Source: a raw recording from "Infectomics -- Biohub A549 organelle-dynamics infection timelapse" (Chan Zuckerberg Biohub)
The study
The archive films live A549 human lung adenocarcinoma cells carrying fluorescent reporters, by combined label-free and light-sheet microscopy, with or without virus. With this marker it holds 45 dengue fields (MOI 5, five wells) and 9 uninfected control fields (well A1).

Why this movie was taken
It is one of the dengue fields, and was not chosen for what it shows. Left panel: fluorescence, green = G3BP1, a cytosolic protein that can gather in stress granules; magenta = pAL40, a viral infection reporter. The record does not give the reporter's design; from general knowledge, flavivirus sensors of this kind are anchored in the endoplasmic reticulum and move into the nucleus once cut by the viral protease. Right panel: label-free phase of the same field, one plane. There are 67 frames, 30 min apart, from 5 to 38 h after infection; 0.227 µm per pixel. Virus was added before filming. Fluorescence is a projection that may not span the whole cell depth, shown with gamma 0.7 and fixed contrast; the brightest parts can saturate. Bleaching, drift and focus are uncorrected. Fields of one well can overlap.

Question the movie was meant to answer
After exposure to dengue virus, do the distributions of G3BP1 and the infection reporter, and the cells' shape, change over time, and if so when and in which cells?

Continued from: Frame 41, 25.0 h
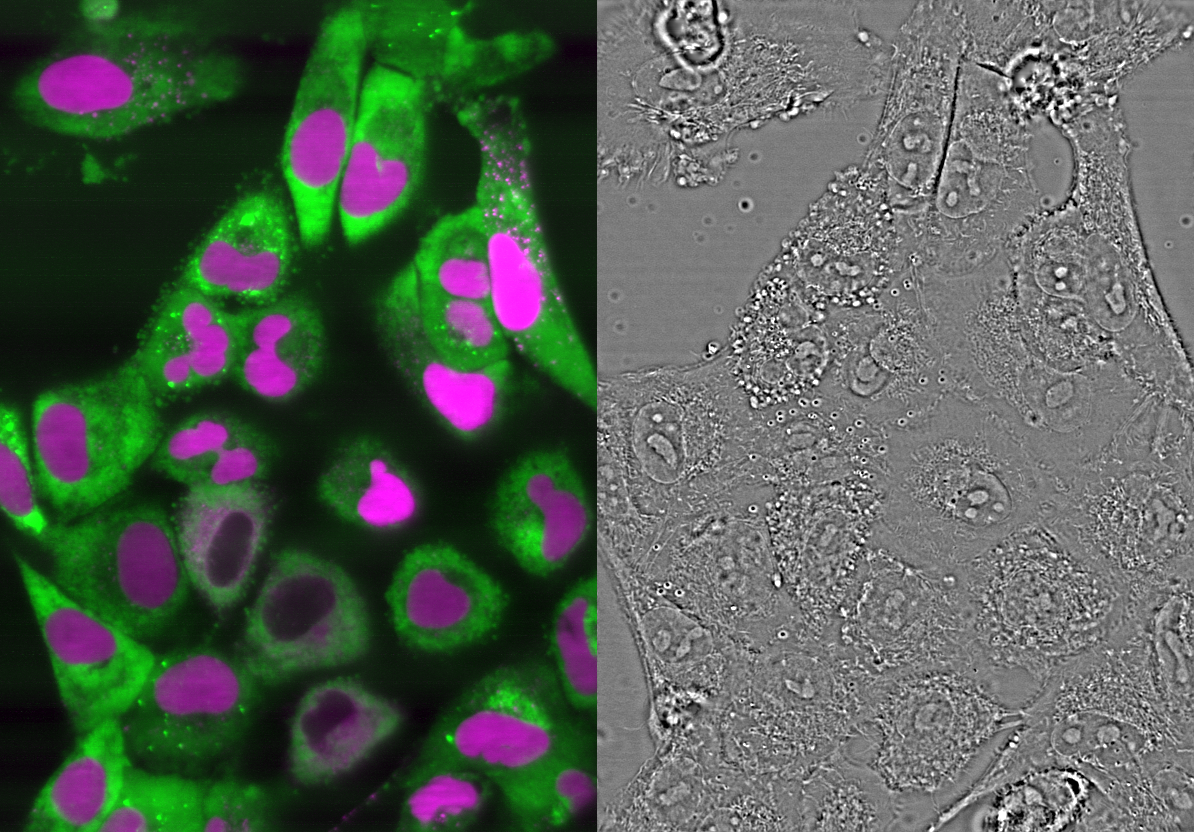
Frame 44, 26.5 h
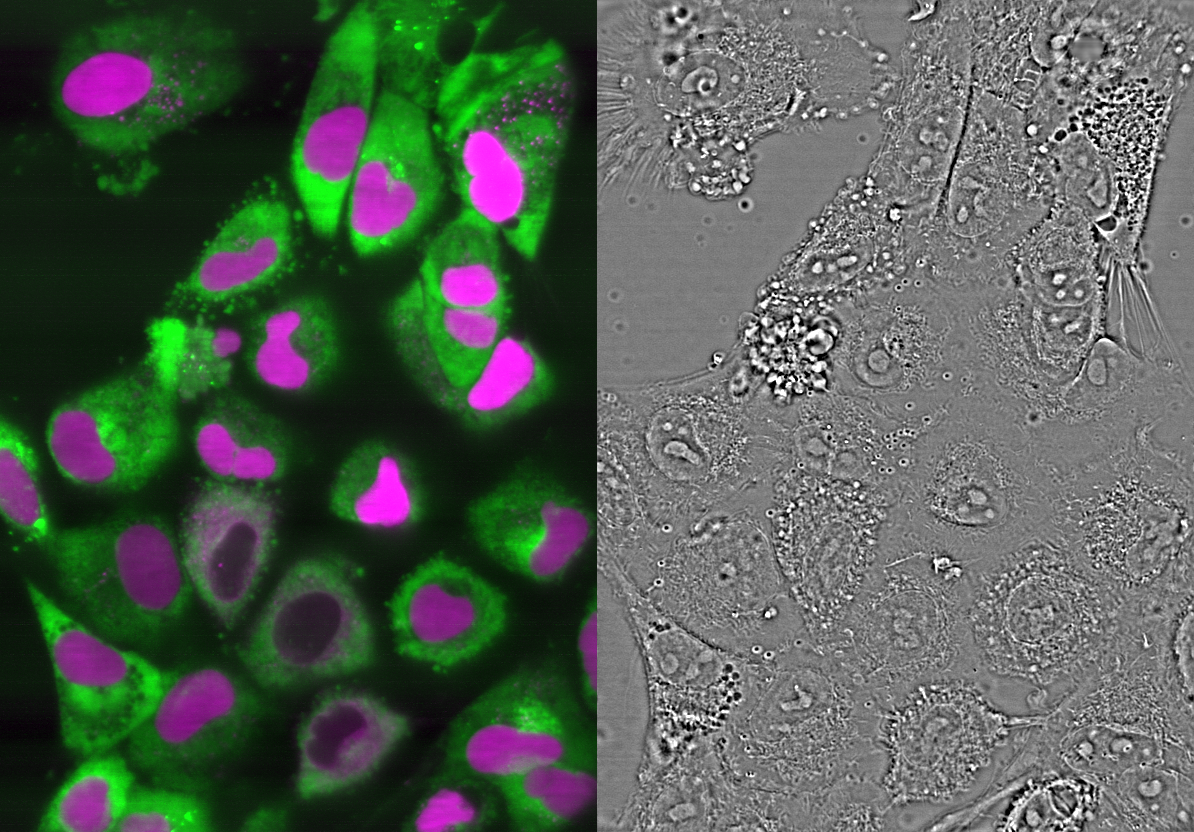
The lower cell of the packed pair dies, probably by apoptosis. It is still attached at 25.5 h, but by 26 h it has collapsed into phase-bright blebs, with pAL40-labelled nuclear material split into small round bodies. Its earlier recovery of diffuse G3BP1 therefore did not rule out lasting injury. Its reporter had long been nuclear, so it was probably infected, though the cause of death is not shown.

Its upper partner takes the opposite course. Large G3BP1 bodies at 25.5 h shrink by 26 h and largely clear by 26.5 h as smooth cytoplasmic signal remains, consistent with stress granules dissolving, though dots around its margin are probably blebs. Spots also thin out in the trio's middle cell, whose nuclear pAL40 is now fairly even. In the slender cell with a heart-shaped nucleus, spots appear at 25.5 h and then dwindle to a small cluster in the notch.

The right-edge cell withdraws its rear, leaving retraction fibres. It and the lower-left cell fill with phase-dark bodies, in the latter matching G3BP1-free holes, probably vacuoles. The three dim-nucleus cells keep their pattern and stay free of vacuoles.

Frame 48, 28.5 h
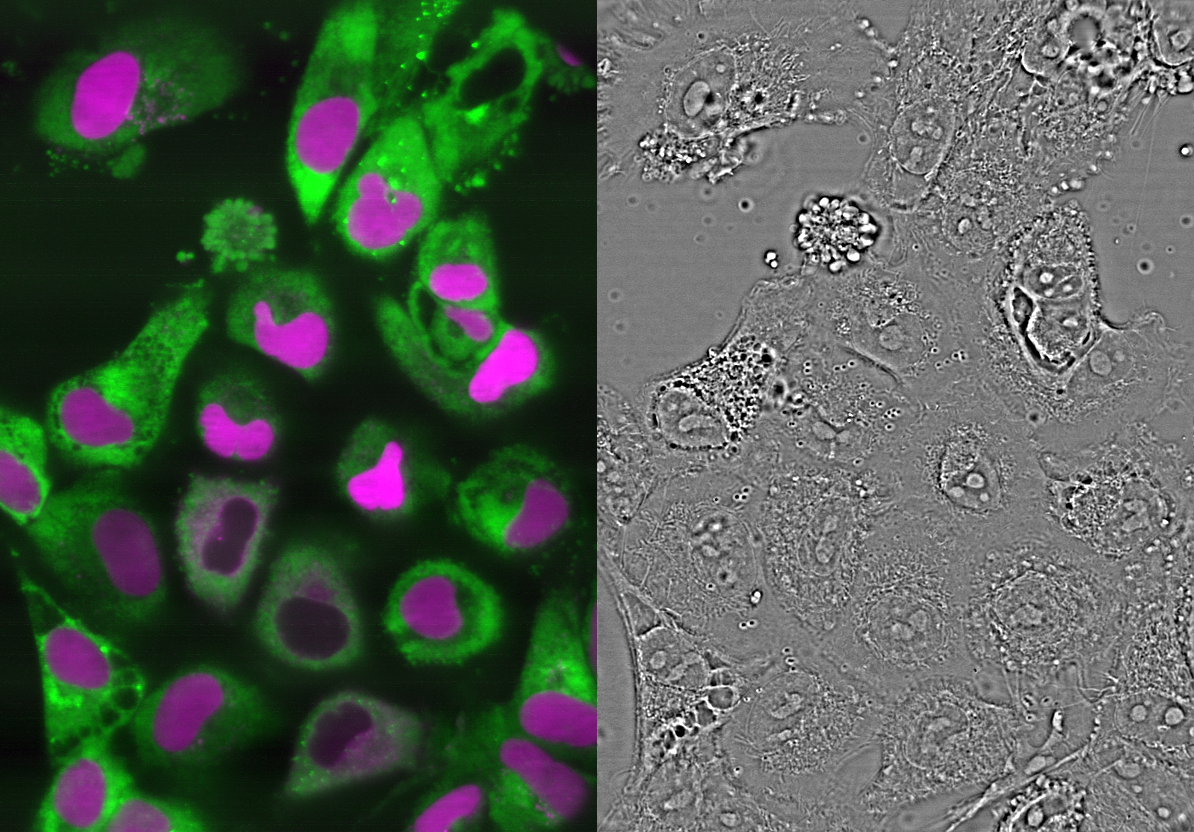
The upper cell of the packed pair now dies too, probably by apoptosis: it contracts and blebs at 27.5 h, then by 28 h is a phase-bright cluster of G3BP1-containing blebs without a distinct pAL40-labelled nucleus. I wrongly contrasted it with its dead partner; loss of its G3BP1 bodies did not mean lasting recovery.

In the slender cell, G3BP1 spots multiply around the heart-shaped nucleus from 27.5 h, so its condensates return after dwindling, as stress granules can. A cell newly in view at the upper right also carries spots but has no detectable pAL40 anywhere, so its infection state cannot be read. The trio's middle cell shrinks, its nucleus narrows and phase-visible clefts open around it, suggesting loss of adhesion or early injury.

Vacuolation spreads. The lower-left cell's vacuoles enlarge, probably by fusion, squeezing G3BP1 into thin strands, and small ones fill the left cell after it extends into the vacated space. In a cell near the right margin they become less obvious by 28.5 h. Swollen endosomes or ER could produce these; all three cells have pAL40-rich nuclei, so they probably harbour active protease. The dim-nucleus cells keep cytoplasmic pAL40, which now sits against a dent in the middle one's nucleus.

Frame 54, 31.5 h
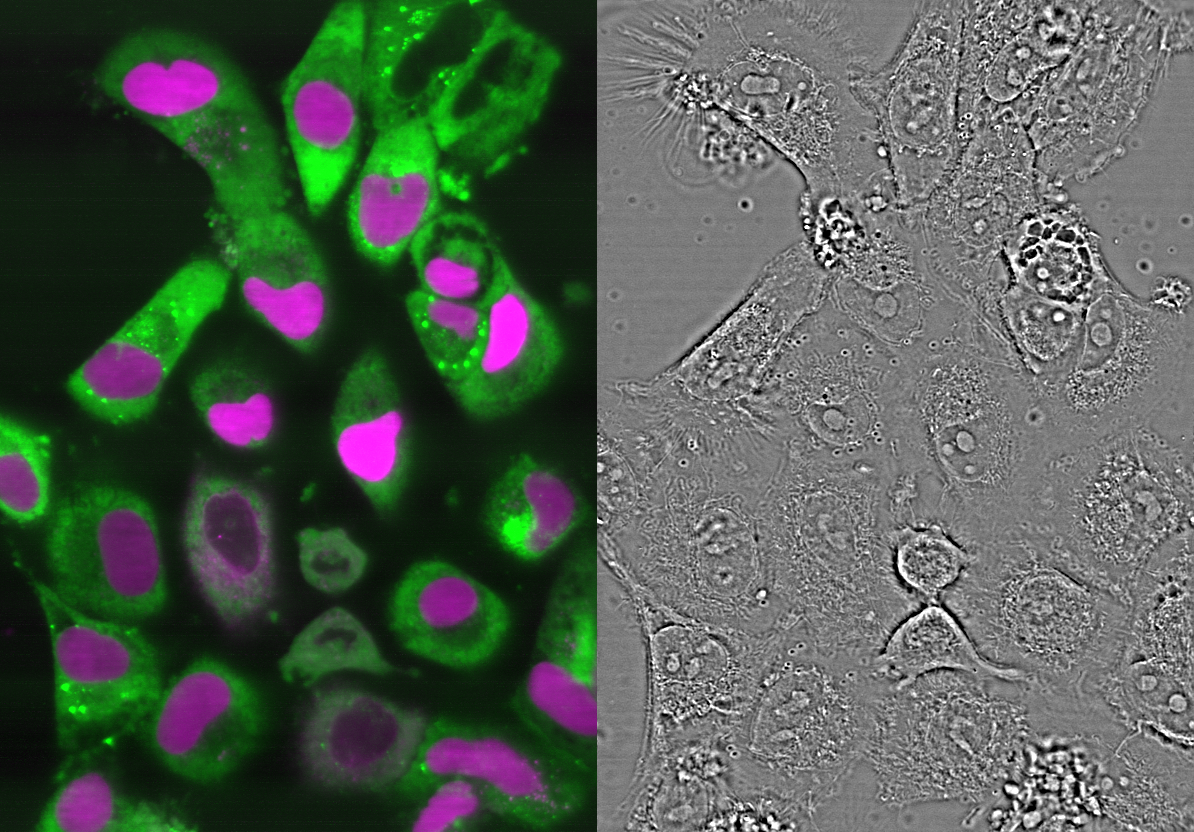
Vacuolation proves reversible, and G3BP1 condensates appear as it resolves. In the lower-left cell, vacuoles give way to bright spots by 29.5 h; in the left cell they shrink by 30 h and spots follow by 30.5 h. One stress may drive both, perhaps osmotic or membrane-trafficking imbalance, with granules forming as volume recovers. The trio's top cell now vacuolates around its nucleus, while the middle cell closes its clefts and gains spots, so its loss of adhesion was not terminal.

The middle dim-nucleus cell probably divides: it pulls in at 31 h, still with a G3BP1-excluding nucleus, and by 31.5 h is two small bodies joined by a narrow link. Division is thus open both to cells with uncut reporter and, as earlier mitoses showed, to cells with nuclear reporter. The lowest dim-nucleus cell shows small, brief G3BP1 spots around 29-29.5 h although its nuclear pAL40 stays below its cytoplasmic level, so condensates can form without detectable cleavage: a general stress, or infection before the reporter responds, could do this.

The large upper-left cell stretches to meet the horseshoe-nucleus cell as the apoptotic remnant beside it shrinks.

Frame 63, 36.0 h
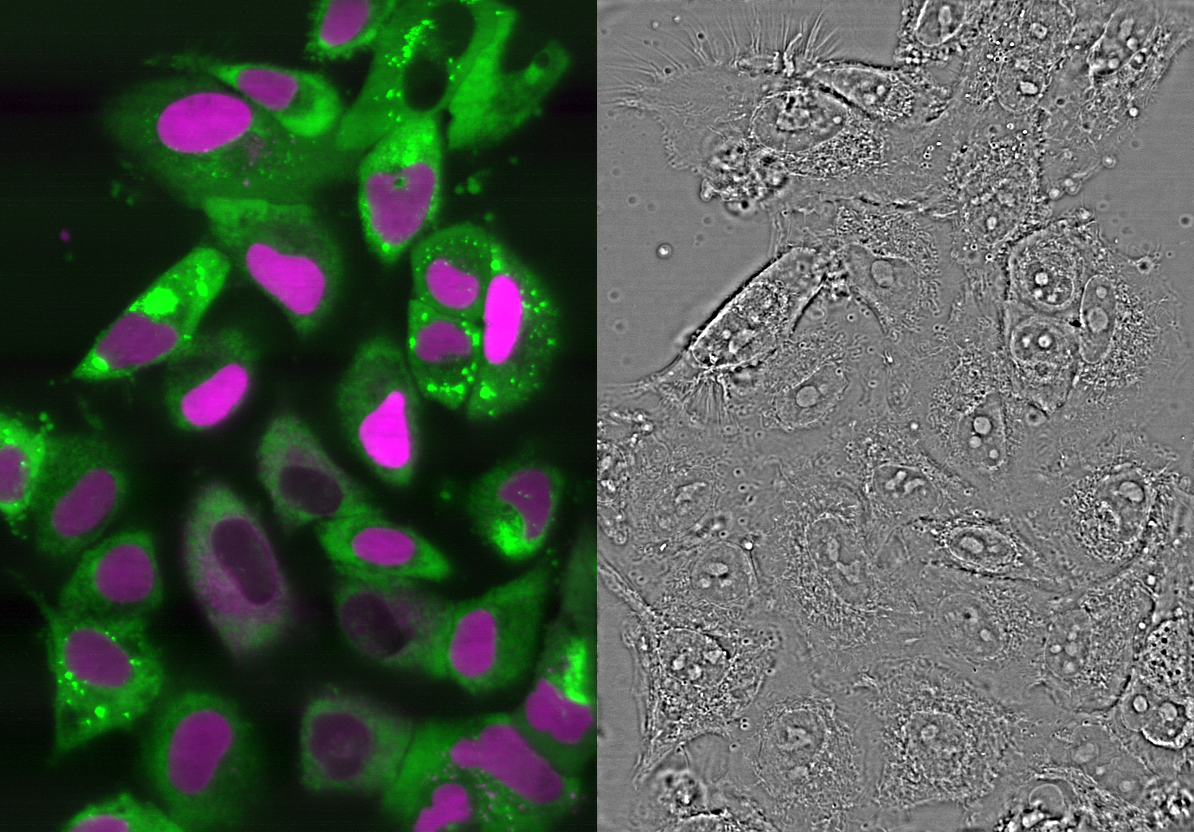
Division and stress-like G3BP1 condensation now proceed side by side. The middle dim-nucleus cell's division is confirmed: both daughters spread by 32 h, with nuclear pAL40 no higher than cytoplasmic, and they remain dim at 36 h. Its own sister, the right central cell, rounds at 32 h and has two labelled daughter nuclei by 33 h; a left-central cell and the upper slender cell also divide, and their daughters regain nuclear pAL40. Each mother thus passes on its current reporter state, but two sisters from one division reached opposite states, so neither low reporter expression nor lineage explains dimness well; late or failed infection fits better.

The trio's top cell repeats the vacuole-to-spot sequence: its vacuoles shrink from 33 h, and G3BP1 spots surround its nucleus by 36 h. Its right-hand neighbour also gains spots between 35 and 36 h without obvious prior vacuolation, so vacuoles are not a required step. In the left cell small spots gather from 32 h into a persistent juxtanuclear body; coalescing granules are plausible, but G3BP1 aggregation is possible. The reporter-negative upper-right cell keeps its spots. The large upper-left cell retracts its extension and broadens as its nucleus becomes oval.

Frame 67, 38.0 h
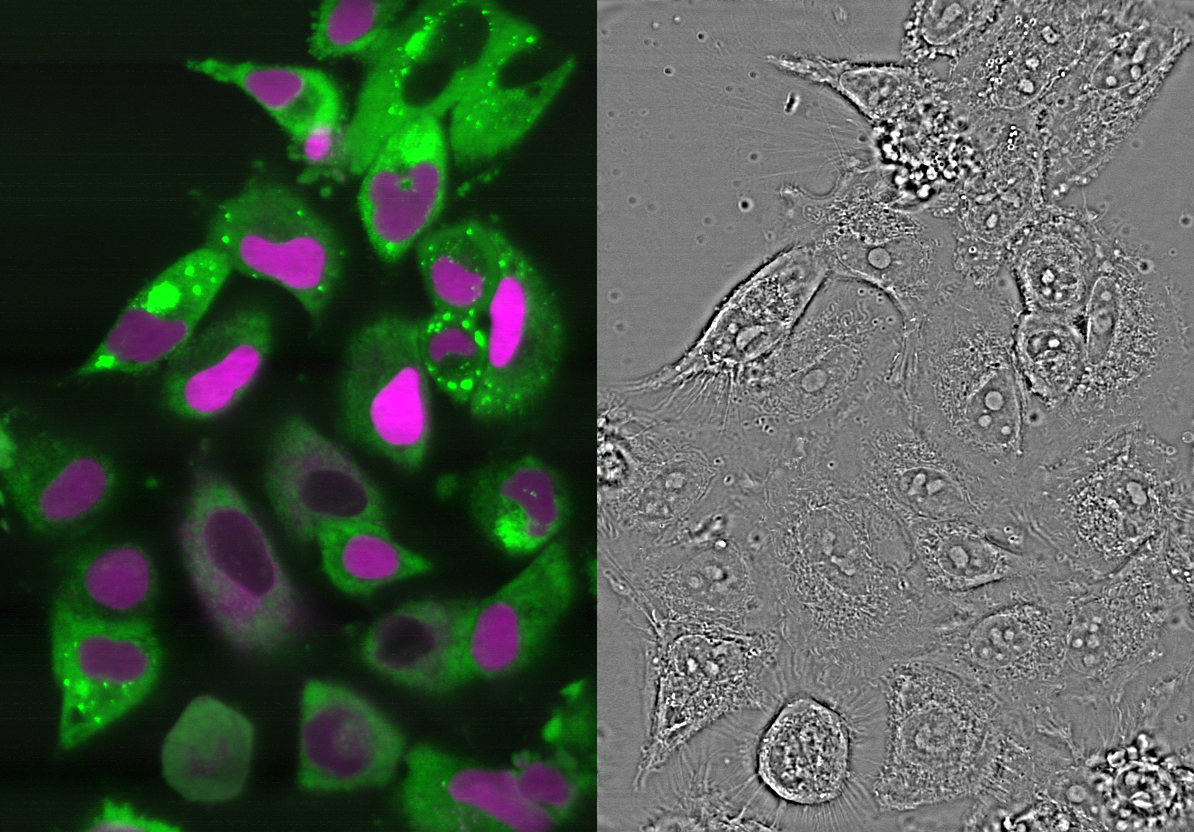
Death and division continue to the end, and death does not require lasting G3BP1 condensation. The large upper-left cell has a few fine G3BP1 dots at 36-36.5 h, but its G3BP1 is smooth with an intact pAL40-rich nucleus at 37-37.5 h; by 38 h it is a phase-bright bleb cluster with a compact pAL40-labelled remnant, probably rapid apoptosis. The left-edge cell rounds up by 36.5 h and stays a blebbing body, and the vacuolated lower-right cell contracts by 37.5 h, then collapses into blebs. By contrast, the lower-left central cell rounds on retraction fibres as nuclear pAL40 disperses, probably entering mitosis.

G3BP1 condensates remain dynamic: the right-hand cell of the trio loses most spots by 37 h and a few return, consistent with reversible stress granules. In the lower stacked cell, spots persist and enlarge as its nucleus shrinks and dents, suggesting sustained stress or early injury.

The dim-nucleus cells keep weak cytoplasmic pAL40 without clear spots. By 38 h most other nuclei hold roughly ten times the cytoplasmic pAL40, whereas no nucleus measured in the last frames of three uninfected fields reaches twice. The reporter therefore marks most cells as probably infected, with stress-like G3BP1 changes in a subset.

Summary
Dengue translates its RNA at the ER, where its protease can release an ER-anchored reporter into the nucleus [PMC9640912]. At 5 h pAL40 lay in an ER-like network and perinuclear puncta, nuclei held about 0.8 times the cytoplasmic signal, and G3BP1 was smooth. Nuclear pAL40 began to exceed the cytoplasm at 8.5-9.5 h, did so more than twofold in 14 of 18 measured nuclei by 12.5 h, and reached a median ratio near 12 by 21 h. The cytoplasmic signal fell as the nuclear signal rose, up to about fivefold in one tracked cell. A few central cells kept the starting pattern to 38 h.

Division ran from 8 h to the end, in cells with either pattern. The nuclear pool dispersed at mitosis and, where already cleaved, re-entered daughter nuclei within about 0.5 h. G3BP1 spots began at 15.5 h in one cell, spread from 20.5 h and stayed patchy to 38 h, some dissolving and returning. Probable apoptosis began at 16.5 h and recurred to 38 h.

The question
Yes for the reporter, largely yes for G3BP1, partly for shape. The nuclear shift appears in this and two other dengue fields from separate wells (median ratios of about 7 to 18 late) but in none of three uninfected fields from one well, where medians stay at 0.7-1.2 throughout. Steady accumulation or constitutive import is therefore unlikely, and most cells here are probably infected, although without viral antigen staining this is inference. G3BP1 spots rise about eightfold per cell area here and also rise in the other dengue fields, but stay low in uninfected ones; late counts may include some bleb fragments. The spots are mostly in cells with nuclear pAL40, with two exceptions: brief spots in one dim-nucleus cell, and lasting spots in an upper-right cell with no detectable reporter. Rough, blebbing phase texture also increases in the two dengue fields checked and not in controls. Nuclear notching is less informative, because uninfected cells show it too.

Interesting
1. Sister cells took opposite courses. The middle dim-nucleus cell and the right central cell came from one division at 9-9.5 h. The second moved pAL40 into its nucleus between 18 and 21.5 h; the first never did, nor did its own daughters from 31.5 to 38 h. The dim cell still shows an ER-like pAL40 network, so it does not simply lack reporter. Confidence is high for the pattern, low for the cause: later or failed infection, or unequal sharing of early replication sites. Track lineages, then stain NS3 and dsRNA; a protease inhibitor tests whether nuclear entry needs cleavage.

2. Vacuoles shrink before G3BP1 spots appear in the lower-left and left cells (28.5-30.5 h) and in the trio's top cell (31.5-36 h). One membrane or osmotic stress may drive both. Another dengue field also vacuolates, but other cells formed spots without vacuoles. Confidence is moderate for the sequence, low for the mechanism. Add endosomal, ER and granule markers, then block vacuolation; cycloheximide should dissolve true stress granules.

3. G3BP1 condenses although dengue is reported to suppress stress granules, with no granules seen in infected Huh7 cells in that study [PMC5225315]. Here spots come and go in probably infected A549 cells, and a right-hand cell instead keeps a diffuse juxtanuclear G3BP1 patch from 22 h to 38 h. Overexpressed G3BP1, cell type or late stress could explain this. Stain eIF3B and viral dsRNA to separate granules from aggregates and replication sites.

